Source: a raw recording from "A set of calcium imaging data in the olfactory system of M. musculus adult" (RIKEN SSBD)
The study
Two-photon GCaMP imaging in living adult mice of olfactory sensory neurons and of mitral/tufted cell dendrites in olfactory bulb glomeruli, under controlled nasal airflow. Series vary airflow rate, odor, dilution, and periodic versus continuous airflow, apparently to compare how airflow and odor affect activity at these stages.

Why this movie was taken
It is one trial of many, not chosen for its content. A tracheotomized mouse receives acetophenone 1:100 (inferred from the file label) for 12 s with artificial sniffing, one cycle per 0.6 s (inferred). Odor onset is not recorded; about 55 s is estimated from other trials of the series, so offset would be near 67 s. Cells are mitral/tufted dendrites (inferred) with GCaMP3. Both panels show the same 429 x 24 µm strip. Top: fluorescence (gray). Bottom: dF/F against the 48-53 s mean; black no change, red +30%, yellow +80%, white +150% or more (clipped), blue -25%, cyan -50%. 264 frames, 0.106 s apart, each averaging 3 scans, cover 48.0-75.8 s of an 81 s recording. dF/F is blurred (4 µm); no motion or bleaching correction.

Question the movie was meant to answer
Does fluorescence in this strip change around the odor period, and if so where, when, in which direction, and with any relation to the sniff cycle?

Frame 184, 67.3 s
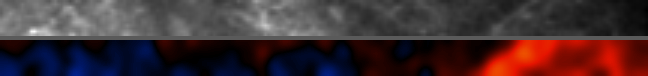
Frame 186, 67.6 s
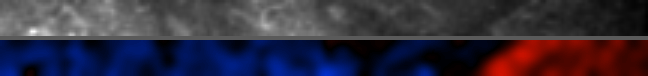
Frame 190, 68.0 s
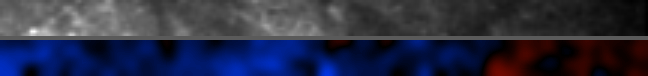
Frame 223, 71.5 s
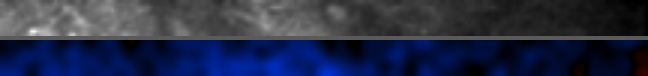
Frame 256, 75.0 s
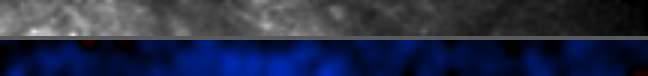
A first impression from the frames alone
Dendrites driven by airflow lose both calcium level and sniff ripple after odor, then regain both over several seconds. From 67.3 s the bright glomeruli fall below their pre-odor cycle mean, to about 15% in the second. Their 0.60 s ripple nearly disappears (about 3% near 68 s), then regrows to 6% by 71.5 s and about 9% by 75 s while the level climbs back to about 8% below the mean. The far glomerulus had the largest odor response but almost no airflow ripple, and it shows only a small fixed deficit. The low therefore follows prior airflow sensitivity, not odor response size. A plausible cause is cross-adaptation or lasting presynaptic inhibition of sensory axons carrying an airflow signal, which would mean odor temporarily blinds some glomeruli to airflow. Postodor inhibition of the dendrites or a brief flow disturbance from the odor valve could look similar. The course is measured from the frames; the mechanism is inference.

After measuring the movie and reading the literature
After odor, smell-circuit dendrites briefly lose sniff rhythm
In one trial in one mouse, when a 12-second odor ended, calcium in a strip of olfactory bulb dendrites fell below its earlier level and its small rise and fall with each artificial sniff shrank to about a third, both returning part-way over the next eight seconds.

What would settle the cause could not be run: blank-valve trials, a flow trace, sensory-axon imaging, a calcium-insensitive channel and repeats are all absent. This is one trial in one mouse, and only the time course is shown.

Mitral and tufted dendrites carry a small calcium rhythm at the sniff rate even without added odor, often attributed to airflow acting on sensory neurons. Here that rhythm weakens when a 12 s odor ends. In the second glomerulus 13 of 13 post-odor cycles have a smaller ripple than any of 11 pre-odor cycles. The level drops about 20% in the gray panel or 15% in the dF/F panel, and ripple amplitude falls from about 0.08 to 0.025, then climbs through 0.037 and 0.051 to 0.063 while the level returns to -11% (gray) or -8% (panel). Frequency and phase hold. Ripple stays above off-frequency noise, so it is reduced, not abolished.

Two parts of the first reading need correction. The ripple loss reaches 5 of 6 regions, including ones not named, with 13-47% of the ripple left at first and significant unevenness; the sixth, the far glomerulus, has too little ripple to judge. And the far deficit is not small and fixed. It grows as the large odor response decays, reaching that of the other regions in the gray panel; dimness and unsubtracted offset make it look small in dF/F.

That the low follows airflow sensitivity is only suggested. Blocks with more pre-odor ripple fall further, but a spatial shift null reaches the same correlation in 1 of 36 to 4 of 54 arrangements, odor response is partly confounded, and the neuropil with strong ripple keeps the largest fraction.

Could processing make it? Averaging three scans trims the ripple by 5% throughout, and lateral shift correction leaves the low unchanged. Image correlation does fall and partly recover, and a common loss of several percent from focus or light may sit under the level; it would not cut fractional ripple to a third. Only 48-75.8 s is shown, so full recovery is not seen.

A temporary cut in sniff-locked sensory drive would lower level and ripple together, and the slope is compatible with that under an assumed indicator decay (inference). Postodor inhibition with a supralinear indicator, or a slow flow change, remain open.

The nearest paper opened, PMC4585128, shows odor lowering later odor responses by peripheral adaptation. What remains new is a seconds-long weakening of the no-odor sniff rhythm. The likely source paper could not be read.

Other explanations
Postodor inhibition of M/T dendrites or network (about 27%). For: loss across most of the strip; GCaMP3 is supralinear at low calcium (established knowledge), so a lower level alone shrinks ripple. Against: two equally bright areas differ in low with their ripple (F0 0.40, ripple 0.03, low -0.10; F0 0.39, ripple 0.08, low -0.21), but odor response differs there too.
Altered nasal flow at valve closure with slow flow recovery (about 18%). For: reduces ripple widely and level in proportion to airflow sensitivity. Against: no frequency or G2 phase shift; the fraction left is uneven (chi2 12.8, 4 df), although nonlinear responses could explain that; seconds is long for a valve transient. Not excluded.
Motion, focus, bleaching or display as main cause (about 10%). For: lateral shift up to 0.4 bins (about 0.8 um), image correlation 0.96 to 0.88 and back to 0.93; at the end all regions sit at -0.06 to -0.11, so a common loss of several percent (focus, bleaching, light) may underlie part of the level. Against: correcting the shift leaves the G2 low at -0.199; bleaching does not recover; a uniform loss of light does not reduce fractional ripple to a third; ripple phase differs between regions.

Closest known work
Nearest opened: PMC4585128 (passages read): 30 s odor lowers later glomerular odor responses for minutes, attributed to peripheral adaptation. Same: odor history lowers input. Left as new: the reduced response is the no-odor sniff ripple and its level, over seconds.
PMC13116878 (passages read): summarizes that airflow drives about 50% of sensory-axon glomeruli and mitral dendrites of about 80%, with glomerulus-specific strength. Same: airflow-dependent baseline. Different: no seconds-scale loss after odor in the passages read.
PMC7198493 (passages read): odor and mechanical stimuli share a cAMP pathway in receptor neurons; a depressed phase follows mechanical puffs is scored, and OMP knockouts are silenced by repeated stimuli. Same: a possible route for cross-adaptation. Different: epithelial slices, no odor-then-airflow test in the passages read.
PMC8059884 (passages read): M/T calcium suppression usually comes with lowered glutamate, possibly sensory adaptation. Different: its suppression window ended 0.5 s after odor offset.
PMC7378796 (passages read): sniff-locking in sensory axons and mitral/tufted cells; no post-odor loss in the passages read.
PMC3610170 (passages read): M/T imaging with sniff-predicted habituating responses; no post-odor low in the passages read. PMC8275716 (no match), PMC8369031 (only references matched), PMC7073388 (respiration-locked calcium; no matching aftereffect in the passages read).

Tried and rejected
Repeated frames (none) and saturation (0.04%). Ripple as off-frequency noise: rejected. Frequency change or G2 phase reset: rejected. Frame averaging: a 0.106 s mean lowers a 1.67 Hz ripple by about 5%, equally before and after. Lateral shift as cause of the low: rejected (G2 -0.198 to -0.199 after correction with either sign); axial shift cannot be tested. Odor-response size as sole predictor: rejected at x<160, not in bright blocks. Far glomerulus as a clean control: rejected. Equal fractional ripple loss everywhere, which I first assumed: rejected (chi2 12.8, 4 df). First registration script failed, rerun as a check. Ripple recovering before level: about 1.5 standard errors, not claimed.

